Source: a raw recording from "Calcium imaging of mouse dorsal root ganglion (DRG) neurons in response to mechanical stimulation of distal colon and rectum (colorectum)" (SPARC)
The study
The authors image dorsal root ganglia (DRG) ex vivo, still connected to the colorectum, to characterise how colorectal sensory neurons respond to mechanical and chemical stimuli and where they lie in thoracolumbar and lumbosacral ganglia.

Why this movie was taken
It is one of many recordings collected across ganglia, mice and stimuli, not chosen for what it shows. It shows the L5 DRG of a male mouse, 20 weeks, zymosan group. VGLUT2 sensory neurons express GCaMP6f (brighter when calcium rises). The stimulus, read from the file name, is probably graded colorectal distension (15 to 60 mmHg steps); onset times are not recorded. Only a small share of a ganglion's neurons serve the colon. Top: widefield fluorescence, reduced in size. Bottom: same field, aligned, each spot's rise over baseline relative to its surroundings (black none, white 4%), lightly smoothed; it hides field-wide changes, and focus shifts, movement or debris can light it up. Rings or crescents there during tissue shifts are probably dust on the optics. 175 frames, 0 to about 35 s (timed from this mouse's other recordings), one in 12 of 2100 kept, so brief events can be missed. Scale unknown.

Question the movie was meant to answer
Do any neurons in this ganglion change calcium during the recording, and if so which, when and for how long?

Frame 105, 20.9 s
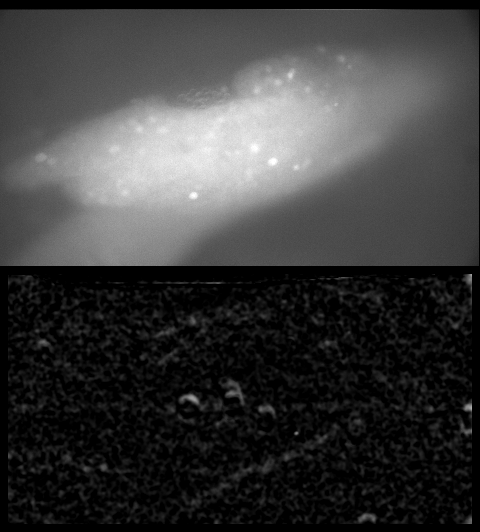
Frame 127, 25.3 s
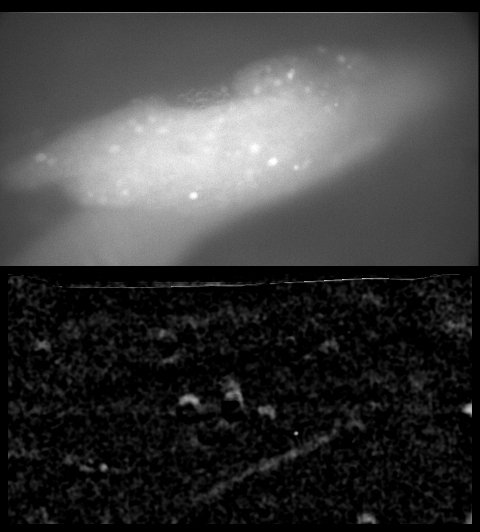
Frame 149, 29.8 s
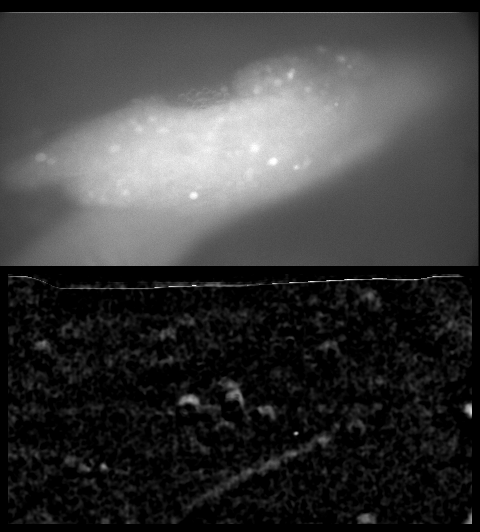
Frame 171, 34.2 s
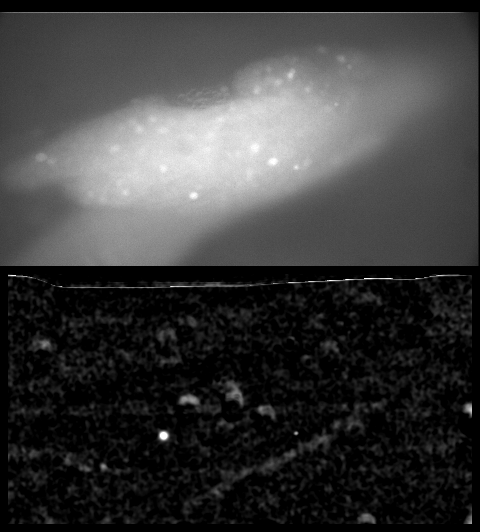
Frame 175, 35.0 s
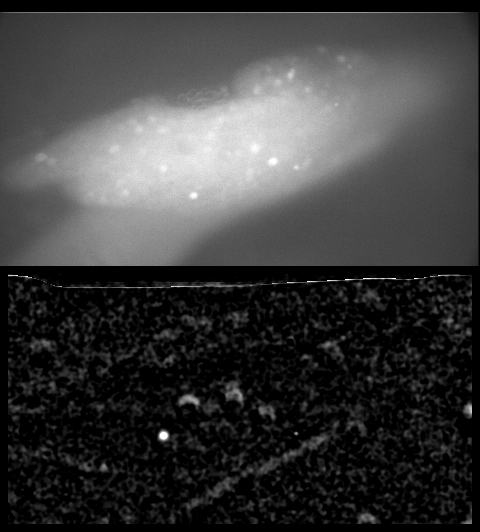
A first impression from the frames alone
One resting-invisible neuron switches on alone and holds high calcium to the end. Seen: no distinct soma stands out here up to 32.0 s. A compact, cell-sized spot is strong at 33.0 s and stays at the top of the map scale through 35.0 s, while arcs, edge line and other somata hardly change. The notes measure nearly 5% raw gain, glow included, climbing over about 1.2 s. Known: GCaMP6f rises quickly after a single burst, so a rise over about a second followed by a plateau suggests a spike train (inference). It is the only convincing event in the movie. The cell has almost no resting signal, so selecting neurons by resting brightness would miss it.

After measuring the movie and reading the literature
One sensory neuron lights up after the stretches
In a mouse sensory ganglion still wired to the bowel, one nerve cell stayed quiet through four tissue shifts that probably mark bowel stretches, then rose in calcium about 7.5 s after the last shift and stayed high to the end; why it did so cannot be settled from this recording.

What could not be tested comes first. There is no valve log, no full-rate stack and no saline L5 recording here, so the cause, the spiking and any effect of zymosan are open.

One neuron does switch on: 1 soma, 1 onset. It is a round spot about 6 pixels wide, indistinct at rest and flat for 31 s. From about 32.0 to 33.0 s it climbs to 9% above its surroundings and is still creeping up at the end. It holds position within about 0.2 pixel and none of 88 other bright spots rises with it. In a search with a sign-flipped control it reaches 15.3 grey levels, against at most 5.7 for the other 9 candidates and 5.9 for false ones.

Averaging, alignment and excerpting are unlikely to have made it. It is visible in the unfiltered top panel, lasts 15 kept frames and is below 255; only the lower map clips. Keeping one frame in 12 does hide spike steps and brief events.

The tissue shifts at about 5, 11, 18 and 24 s, probably the four pressure steps. The cell rises after 0 of 4 and starts about 7.5 s after the last. A control neuron from another mouse follows its steps quickly, so locked responses are detectable. I infer that this is not a direct step response, at 80%. Spontaneous activity is the leading reading at about 50%; a delayed after-response is close behind.

Evidence from the other files is weaker than it first looks. Two other somata show large slow events, but one was already bright at frame 1 and the other rose at 2.1-2.8 s of shear, when flow may have begun, since the control's first response comes at about 1.6 s. Only the present event is clearly away from visible shifts. At its place the Lyr1 shear file starts slightly bright and fades in about 5 s, beyond any random site, but the order of files is unknown. The onset itself repeats in 0 of 3.

The spike-train reading is untested. A linear model from the published 1.3 s transient predicts a slower rise or a rippled plateau, which speaks mildly against steady firing; adaptation or saturation could explain the difference. Nor would the authors have missed the cell for being dim at rest, because they select by variance over time.

The nearest paper opened reports spontaneous activity in 79 of 1616 ganglion neurons in vivo. What is new is only this instance. The next step is the 60-frame-per-second stack with the valve times, and a count of such events in zymosan and saline ganglia.

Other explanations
1) Delayed after-response to distension (about 30%). For: onset follows the last shift, 2-8 s after the step ended depending on whether the 24.2 s shift marks onset or offset (5-s steps). Against: no response during any step. 2) Direct response to a late or extra pressure step (about 15%). For: onset log absent; file timing differs between mice (first shift 5.2 s here, first response 1.6 s in the control). Against: no tissue shift after 24.2 s. 3) Non-spike calcium entry, store release or a stressed cell (about 15%, cuts across the timing rivals). For: smooth plateau; a linear spike model gives rises of 1.9-2.1 s at 5-40 Hz, or plateau ripple of 13% at 2.5 Hz, against 1.0 s and 3% observed. Against: adapting firing or indicator saturation would remove the conflict. 4) Drifting debris, focus or motion (<5%): fixed centroid, five-frame rise, nothing else changes. 5) Processing or clipping (<3%): present in the unfiltered raw panel, pixels below 255.

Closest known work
Nearest: PMC5898788 (opened by keyword): in vivo DRG, GCaMP6s; 79 of 1616 cells had spontaneous fluctuations read as ongoing activity; single-spike decay about 0.7 s. Left as new: only the instance, an L5 cell in an ex vivo colorectal preparation from a zymosan mouse with one held event. PMC11017743 (opened by keyword): spontaneous DRG calcium activity in inflamed mice, lidocaine block used as ground truth, GCaMP6s said to saturate near 0.5 Hz; somatic, L4. PMC7991386 (opened): same rig; evoked responses. PMC6513768 (opened by keyword): same laboratory; L5 held 7 of 791 colorectal afferents, all high-threshold; GCaMP6f returns to baseline in 1-2 s and sums above 0.5 Hz. PMC6529466 (opened by keyword): spontaneous DRG activity after nerve transection. PMC12140901 (opened by keyword): clustered firing of adjacent neurons after nerve injury; here one cell acts alone.

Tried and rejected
Clipping as cause of the plateau (rejected). Drift, debris, duplicate frames (rejected). First took the shear spot for the same cell repeating; registration put it 11 px away, a different soma. Second plane: Lyr2_2d shows the same shift sequence (band changes correlate 0.66 at lag 0) and is probably simultaneous, but the shear pair gave no such correlation (-0.09), so simultaneity is not proved; no focal rise at the spot there (-0.3 grey level), and broad defocused light was too noisy to test. Automatic search: in the L6 control it gave 44 positive and 39 sign-flipped candidates, and in the T12 control 6 and 7, so it cannot count slow events there and gives no rate across mice; it did find the known L6 responder. A weak 1-2% wander at (157,160) in Lyr2_2d was not clearly step-locked and stays open. Spike steps in the rise: not testable at 5 Hz.

